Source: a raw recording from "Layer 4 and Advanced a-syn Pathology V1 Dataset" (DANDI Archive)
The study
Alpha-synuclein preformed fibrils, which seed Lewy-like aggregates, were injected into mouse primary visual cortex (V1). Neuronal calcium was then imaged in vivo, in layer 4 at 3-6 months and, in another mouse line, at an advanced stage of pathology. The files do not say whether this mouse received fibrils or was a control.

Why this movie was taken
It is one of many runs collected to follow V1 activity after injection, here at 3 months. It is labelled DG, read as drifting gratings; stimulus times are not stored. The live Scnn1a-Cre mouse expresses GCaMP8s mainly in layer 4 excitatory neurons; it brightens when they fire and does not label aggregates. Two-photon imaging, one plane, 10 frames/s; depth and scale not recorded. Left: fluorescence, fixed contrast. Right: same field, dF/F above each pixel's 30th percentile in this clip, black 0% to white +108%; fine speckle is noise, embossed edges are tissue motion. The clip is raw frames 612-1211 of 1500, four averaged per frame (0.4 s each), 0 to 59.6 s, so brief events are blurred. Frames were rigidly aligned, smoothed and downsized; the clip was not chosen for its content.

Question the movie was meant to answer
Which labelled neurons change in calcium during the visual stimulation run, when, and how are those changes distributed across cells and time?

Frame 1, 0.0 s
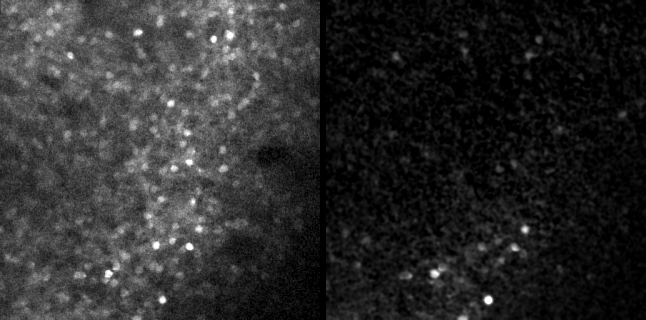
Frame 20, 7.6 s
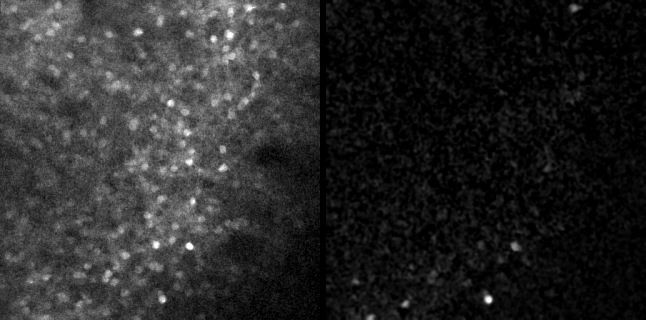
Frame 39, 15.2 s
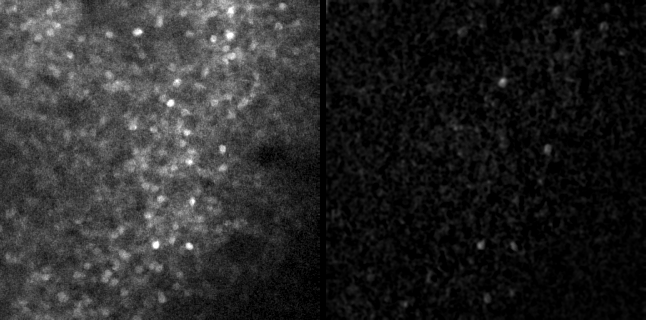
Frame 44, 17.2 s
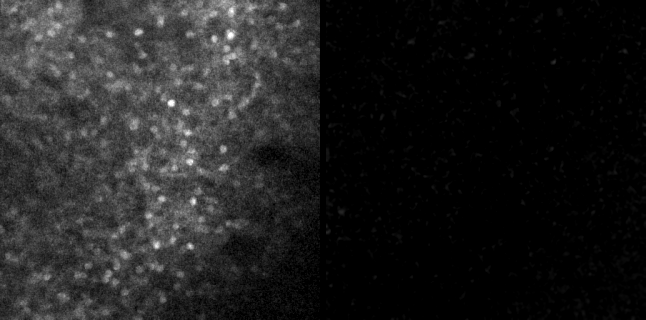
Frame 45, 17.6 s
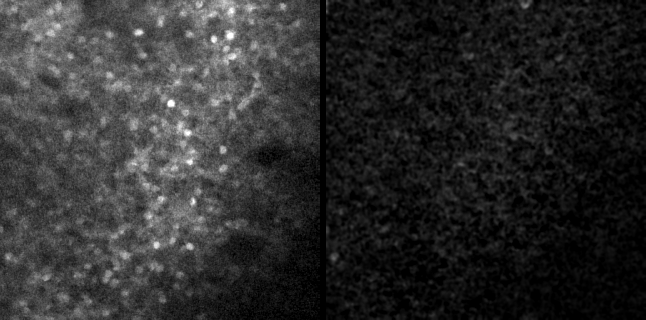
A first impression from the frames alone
The group active at 0 s appears to reassemble as the core of the 37 to 44 s collective episode. Seen: at least four somata raised at 0.0 s (lower-edge soma, far touching-pair cell, band soma, and the soma just above it) occupy the same positions as neurons strongly active at 38.4 to 42.4 s. An upper-flank soma, faint at 0.0 s, is also strong in the later episode. Most are quiet in the near-empty frames at 17.2 and 25.2 s. The notes described the two groups separately. Inference: a recurring ensemble, brought back either by a repeat of a preferred grating about 36 to 40 s later or by recurrent, spontaneous reactivation. The first episode is cut off by the clip start, so the interval is only approximate.

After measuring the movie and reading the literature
Four cells light up twice, 40 seconds apart
In one mouse's visual cortex, four cells active when the clip starts fall quiet for about 20 seconds and are active together again around 37 to 44 seconds, among many cells that were not active before, and why they return cannot be told from this recording.

Four of four named layer 4 cells that glow at the clip start are active again at 37-44 s. That is the claim I keep; that they form the core of an ensemble is not shown.

The four peak within 1-3 px of the same place in both episodes, with motion below 1 px. Their signal is 0.35-1.43 dF/F at the start, about zero on average at 18-35 s and 0.49-0.98 later, at any neuropil weight tried. They were picked for overlapping, so I counted all cells again after removing duplicates. Of 163, 13 were active at the start and 27 later, 7 in both (p=0.0014). So 6 of 13 did not return and 20 of 27 were new. Without the four, overlap is 3 of 9 (p=0.12), and the lower-field pattern match disappears (p=0.70); a whole-field trace remains (r=0.15, p=0.021). At a looser threshold overlap is not significant (p=0.07). A split-half test puts the clip's best match elsewhere, 11.6 with 54.4 s.

The cause is untested. The population mean has a 4.0 s rhythm in 5 of 5 DG runs and not in the single spontaneous run, which suggests a 4 s stimulus cycle. In the later episode 18 of 27 active cells, but only 2 of the four, dip near 40.4 s and rise again. An exact repeat fits badly: cells prefer different lags and no fixed lag is raised across cells. In other movies the opening pattern returned in 2 of 5, not in either other movie of this mouse. Shared visual preference or slow gain is my best account (about 50%); chance with selection is about 25%.

Could processing have made it? Averaging four frames blurs order and onsets but does not place signal in the same cell twice. The cut at raw frame 612 hides the first episode's onset, so the interval is unknown. Each trace is referred to its 30th percentile, so 'silent' means at baseline, not proven absence of firing. Clipping hides amplitudes. Frame-to-frame differences never approach zero, so frames are not repeated.

Recurring ensembles in layer 2/3 of V1 are known (PMC8376248), and layer 4 cells are broadly grating-driven (PMC7092962). What is left is one small instance in a layer 4 line. Treatment is unknown, so nothing follows about alpha-synuclein. The record does not mention it, and no source paper was found.

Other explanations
1. Chance from few, long events plus choosing the overlapping cells (about 25%). For: two episodes, one truncated; 90th-percentile event width 6.8 s; no match in the lower field without the four (p=0.70), overlap without them p=0.12. Against: unselected overlap 7 of 13, p=0.0014; whole-field template p=0.002.
2. Exact repeat of a stimulus after 36-40 s (about 12%). For: 4 s cycle; group correlation best at 39-44 s; lag profile in a check just above shuffle at 44 s (that null wraps and is unreliable). Against: edge, far pair fit best at 40 s, 'above' at 42-44 s; group lag moves 39.2/44.0/47.6 s with window; 36 s fits poorly (r 0.08-0.49); population z at 40 and 44 s only 0.9 and 0.7; no lag raised in all DG movies.
3. Stimulus-independent reactivation (about 10%). For: split-half recurrence in the spontaneous run, p=0.002. Against: its opening pattern does not return (p=0.10), and it is another field, a month later.
4. Artefact (about 3%): see full report.
5. Fibril effect: untestable; group unknown, no control.

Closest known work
Nearest: PMC8376248 (opened, passages): layer 2/3 V1 ensembles recur in spontaneous and grating-evoked activity, tested against shuffles over weeks. Same: groups of V1 cells active together again. Differs: layer 2/3, no fibrils, far more data. Left as new here: only one instance, four cells, in a layer 4 line.
PMC8643497 (opened, passages): striatal fibrils raise layer 2/3 somatosensory activity and whisking-associated correlations, none at rest; other area and layer.
PMC7092962 (opened, passages): about 90% of layer 4 V1 cells respond to drifting gratings, making joint recruitment ordinary.
PMC5030095 (opened, passages): layer 4 locomotion responses not different from layer 2/3, so state gain is plausible.
PMC6971207 (opened, passages): Scnn1a layer 4 grating responses; no recurrence test in those passages.
PMC11785254 (opened, passages): spike coherence in fibril-treated cortex; not V1 in what I read.
PMC4534383, PMC11015011 (abstracts only): shared gain; V1 stimulus ensembles.

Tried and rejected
Whole-clip recurrence test: p=1.0 in the main movie and 0.36-0.998 in four of five others (1778 p=0.002), but its null wraps late frames onto early ones and is inflated (null 0.49 in main); replaced by split halves. There the main movie's strongest match was 11.6 s with 54.4 s (r=0.27), not 0 with 38 s. Fixed-lag cycle matching found no shared lag. First ROI set double-counted the band cell; redone with an 8 px minimum spacing. Fields of the same mouse were compared by eye only.

